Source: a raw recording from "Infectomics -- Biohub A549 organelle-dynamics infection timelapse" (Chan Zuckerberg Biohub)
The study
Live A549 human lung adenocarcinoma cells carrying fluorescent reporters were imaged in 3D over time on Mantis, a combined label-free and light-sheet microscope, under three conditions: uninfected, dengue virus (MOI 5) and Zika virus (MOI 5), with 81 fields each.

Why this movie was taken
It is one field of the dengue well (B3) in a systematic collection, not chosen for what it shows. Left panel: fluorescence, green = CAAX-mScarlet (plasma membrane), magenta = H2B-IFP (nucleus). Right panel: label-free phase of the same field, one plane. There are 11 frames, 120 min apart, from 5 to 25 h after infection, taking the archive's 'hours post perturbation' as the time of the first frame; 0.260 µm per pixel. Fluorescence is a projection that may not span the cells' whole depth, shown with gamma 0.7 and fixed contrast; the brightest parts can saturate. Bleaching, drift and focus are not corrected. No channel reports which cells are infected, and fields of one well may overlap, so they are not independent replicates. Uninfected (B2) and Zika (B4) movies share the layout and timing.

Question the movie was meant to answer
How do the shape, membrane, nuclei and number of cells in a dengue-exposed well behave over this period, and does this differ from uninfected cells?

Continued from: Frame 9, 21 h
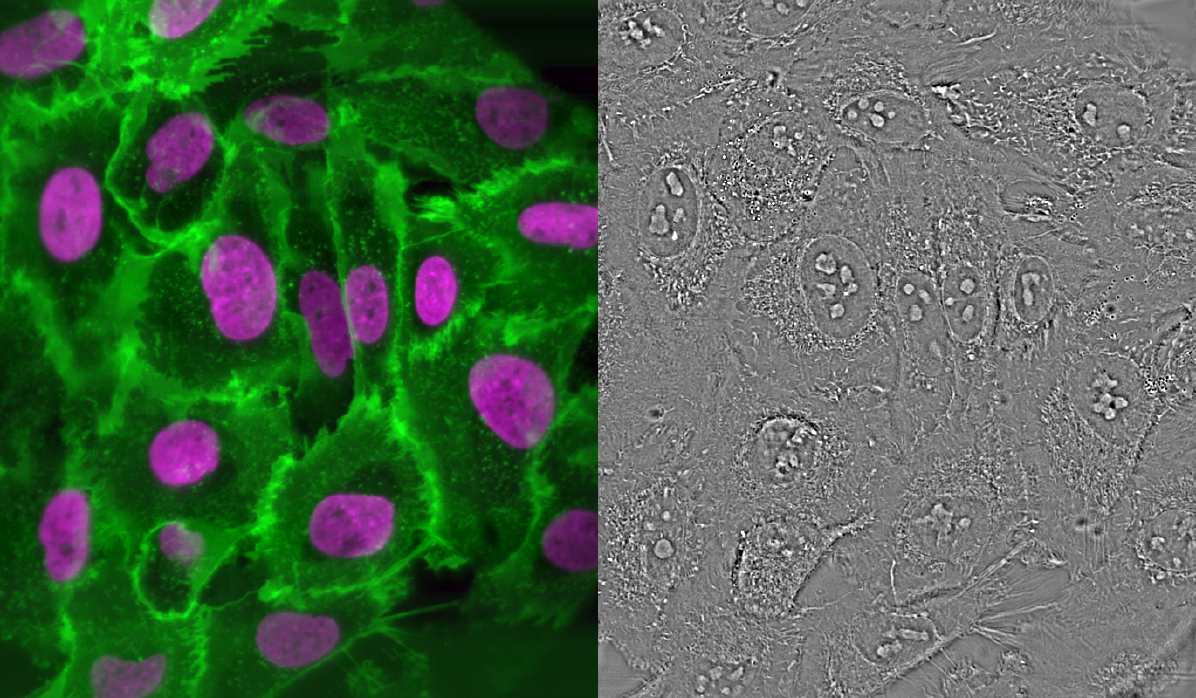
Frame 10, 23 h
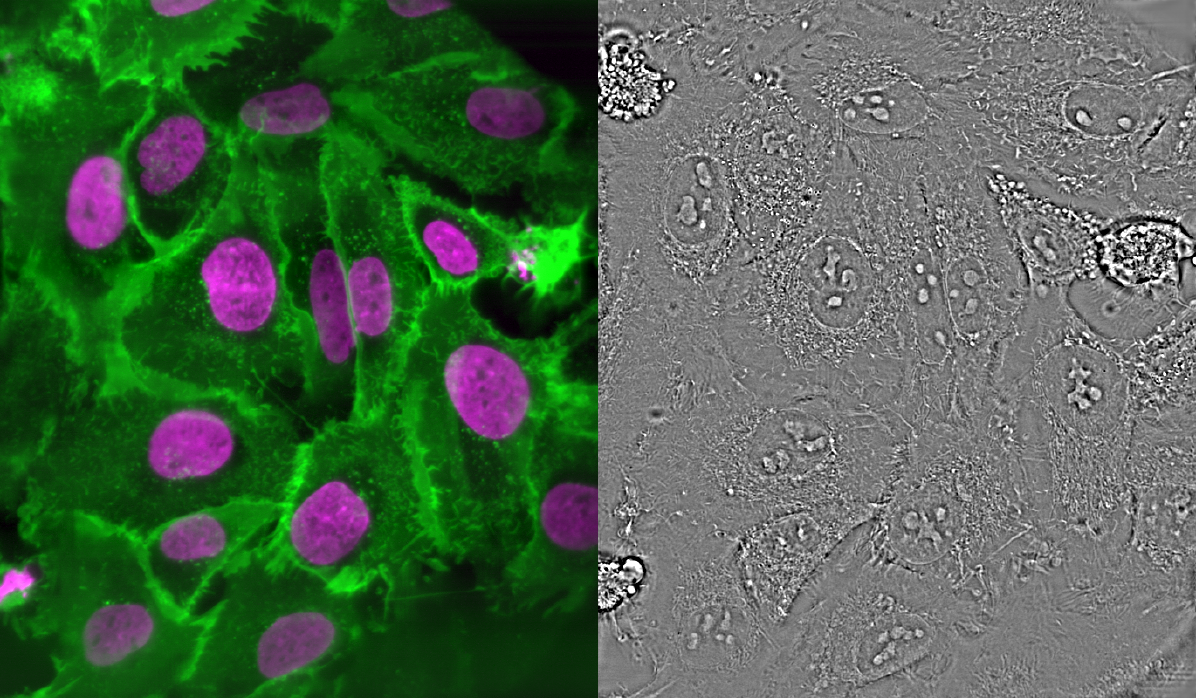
Cell death has now appeared, after none was clearly seen in this field from 5 to 21 h. At the right edge, the flat cell holding the two H2B-bright sister nuclei has collapsed into a thick, granular body with dense CAAX-mScarlet and small, bright H2B fragments. Both nuclei are gone, and an overlapping field shows a single corpse, with beaded membrane remnants, where they lay. Shrinkage with chromatin fragmentation fits apoptosis, completed within two hours. At the left edge, a second rounded body holds compact, bright H2B; a third, higher up, is granular in phase and shows only blurred membrane signal. Intact nuclei nearby have gone, so these are probably their remains, though drifting debris is possible.

The right-hand death has a candidate cause besides virus: a failed division that left the sisters bridged for about 10 h. Dengue is known to kill some A549 cells, with about 16% sub-G1 attributed to MOI 5 in one study, though at 48 h (PMC3817122). Light stress could also contribute. In three uninfected fields I saw no intact nucleus collapse into fragments like this by 23 h.

Gaps have opened beside the right-hand corpse, and the slender cell has shrunk into a fringed triangle still attached to it, its nucleus intact. Elsewhere the sheet is healthy: the former gap cell has re-spread, its nucleus oval again, further favouring reversible contraction.

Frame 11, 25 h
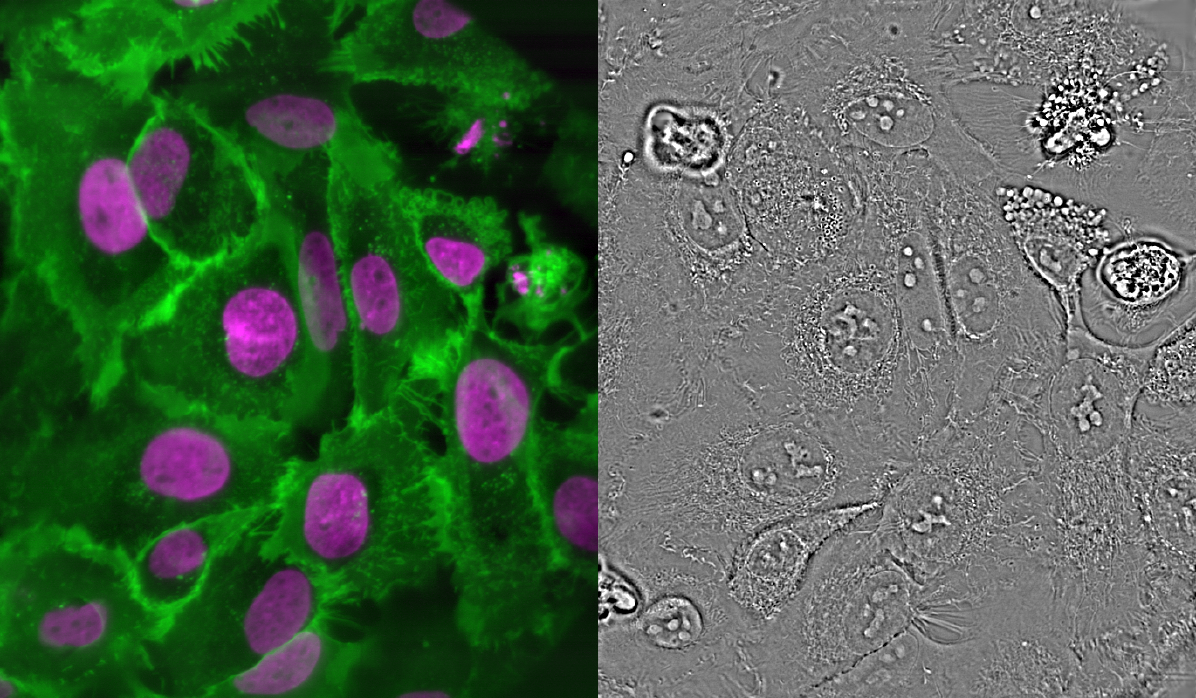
A second cell on the right side of the sheet has died. The upper-right cell, flat with an intact oval nucleus at 23 h, has broken down: H2B is now a dense, bright sliver with scattered fragments, inside a granular, beaded remnant surrounded by bare space. This fits apoptosis. It too had a faulty division behind it: its nucleus was tied to its sister by a thin H2B thread from about 9 to 15 h and still carried a short H2B tail at 23 h. The sister, seen in an overlapping field, is alive with an intact nucleus, so such a bridge does not by itself kill within this time. The earlier corpse is breaking into membrane vesicles around its H2B fragments.

The slender cell between them has grown a crown of ring-like membrane blebs, suggesting strong cortical contraction with membrane detaching from actin. Its compact nucleus is unfragmented, so it may be starting to die or could recover again.

A rounded body at the upper left now lies over living cells with no matching fluorescence. It could be the granular body of 23 h, detached and floating above the imaged depth, or unrelated debris. Beside the left-edge corpse, the lowest cell's nucleus has shrunk by about a quarter in area and is thick-rimmed in phase, though its nucleoli remain.

The former gap cell has contracted again, and two nuclei crowd together near the bottom, probably through inward migration. Death clustering around a day fits dengue damage, but proximity proves neither spread nor infection, and both right-hand deaths followed bridged divisions.

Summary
A549 cells form a motile epithelial sheet, coupling actin-driven protrusion and adhesion to neighbours with division. From 5 to about 13 h this dengue-exposed sheet looked healthy: cells probably divided at the upper edge around 7 h, prometaphase-like chromatin appeared at 9 and 11 h, and the low-CAAX central cell had produced two interphase daughters by 13 h. Two divisions left chromatin bridges: a fine H2B thread between the daughters of about 7 h, and a thicker bridge between two H2B-bright nuclei that appeared between 9 and 11 h. From 15 to 21 h I saw no mitosis here. Cells migrated, closed and reopened gaps, and squeezed one another's nuclei, mostly reversibly; one gap cell repeatedly contracted and re-spread. By 21 h the H2B-bright sisters lay together in what looks like one cell. At 23 h that cell had become a granular body with fragmented H2B, and by 25 h the upper-right cell, from the threaded pair, had done likewise, while the slender cell between them blebbed with an unfragmented nucleus. Most other cells stayed flat, with intact nuclei and nucleoli. Late dengue apoptosis fits this timing, but so does failed division, and the movie does not show infection.

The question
The movie answers this partly. Shape and membrane changed mainly through division and migration until 21 h, then by apoptosis-like collapse and blebbing in a few cells (23–25 h). Nuclei were mostly smooth or temporarily deformed; fragmentation appeared only at 23–25 h. Nuclei in view rose from about 16 at 5 h to 20–22 at 7–15 h, then fell to about 19 at 17–19 h and 16–17 intact at 25 h, but cells cross the field edges, so this is not a growth rate. Mitosis was seen here only through 11 h, yet another field of the dengue well had a mitotic cell at 19 h and its likely daughters at 21 h, so division had not stopped in the well.

Three uninfected fields, two of them possibly neighbours, behaved alike in spreading, ruffling, gap closure and reversible rounding; one had mitotic cells at 13 and 17 h and filled its gap. Approximate nuclear counts ended higher than they began in all three (25 to 31, 14 to 22, 26 to 28). I saw no intact nucleus fragment there, only a small piece of granular debris at 23–25 h. In the dengue well, two other fields, one overlapping this one, also held granular or foamy, vacuolated cells at 23–25 h, although one corpse was already present at 5 h, too early to blame on replication. Late death therefore looks commoner in the dengue well, but with one well per condition and few events this is a lead, not a measured effect.

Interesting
1. One gap cell alternated between a contracted form, with its nucleus pressed aside (5, 15, 21 h), and a re-spread form. This could be a motility cycle or recurrent vacuole swelling. I am fairly confident of the reversibility, less of the cause. Minute-scale 3D imaging with actin and lysosome markers, with myosin inhibition, would test it.

2. Both cells that died on the right had come from bridged divisions. The H2B-bright sisters stretched from about 20 to 45 µm apart (11–17 h), drew back to 18 µm by 21 h, apparently in one cell, and died by 23 h; in the other pair one sister died and one survived. Bridge damage might kill such cells or sensitise them to virus, or the link may be chance. I am confident of the bridges and of which cells died, not of cause. Tracking many bridged and unbridged cells, with DNA-damage and caspase reporters, in infected and control wells would test it.

3. The right-hand deaths at 23–25 h lay close together, with a blebbing cell between them. This could mean local viral spread, signals from dying cells, shared division faults or chance. The clustering is visible but rests on few cells. Caspase reporters, NS3 or double-stranded RNA staining after imaging, and spatial statistics across independent wells would separate these.

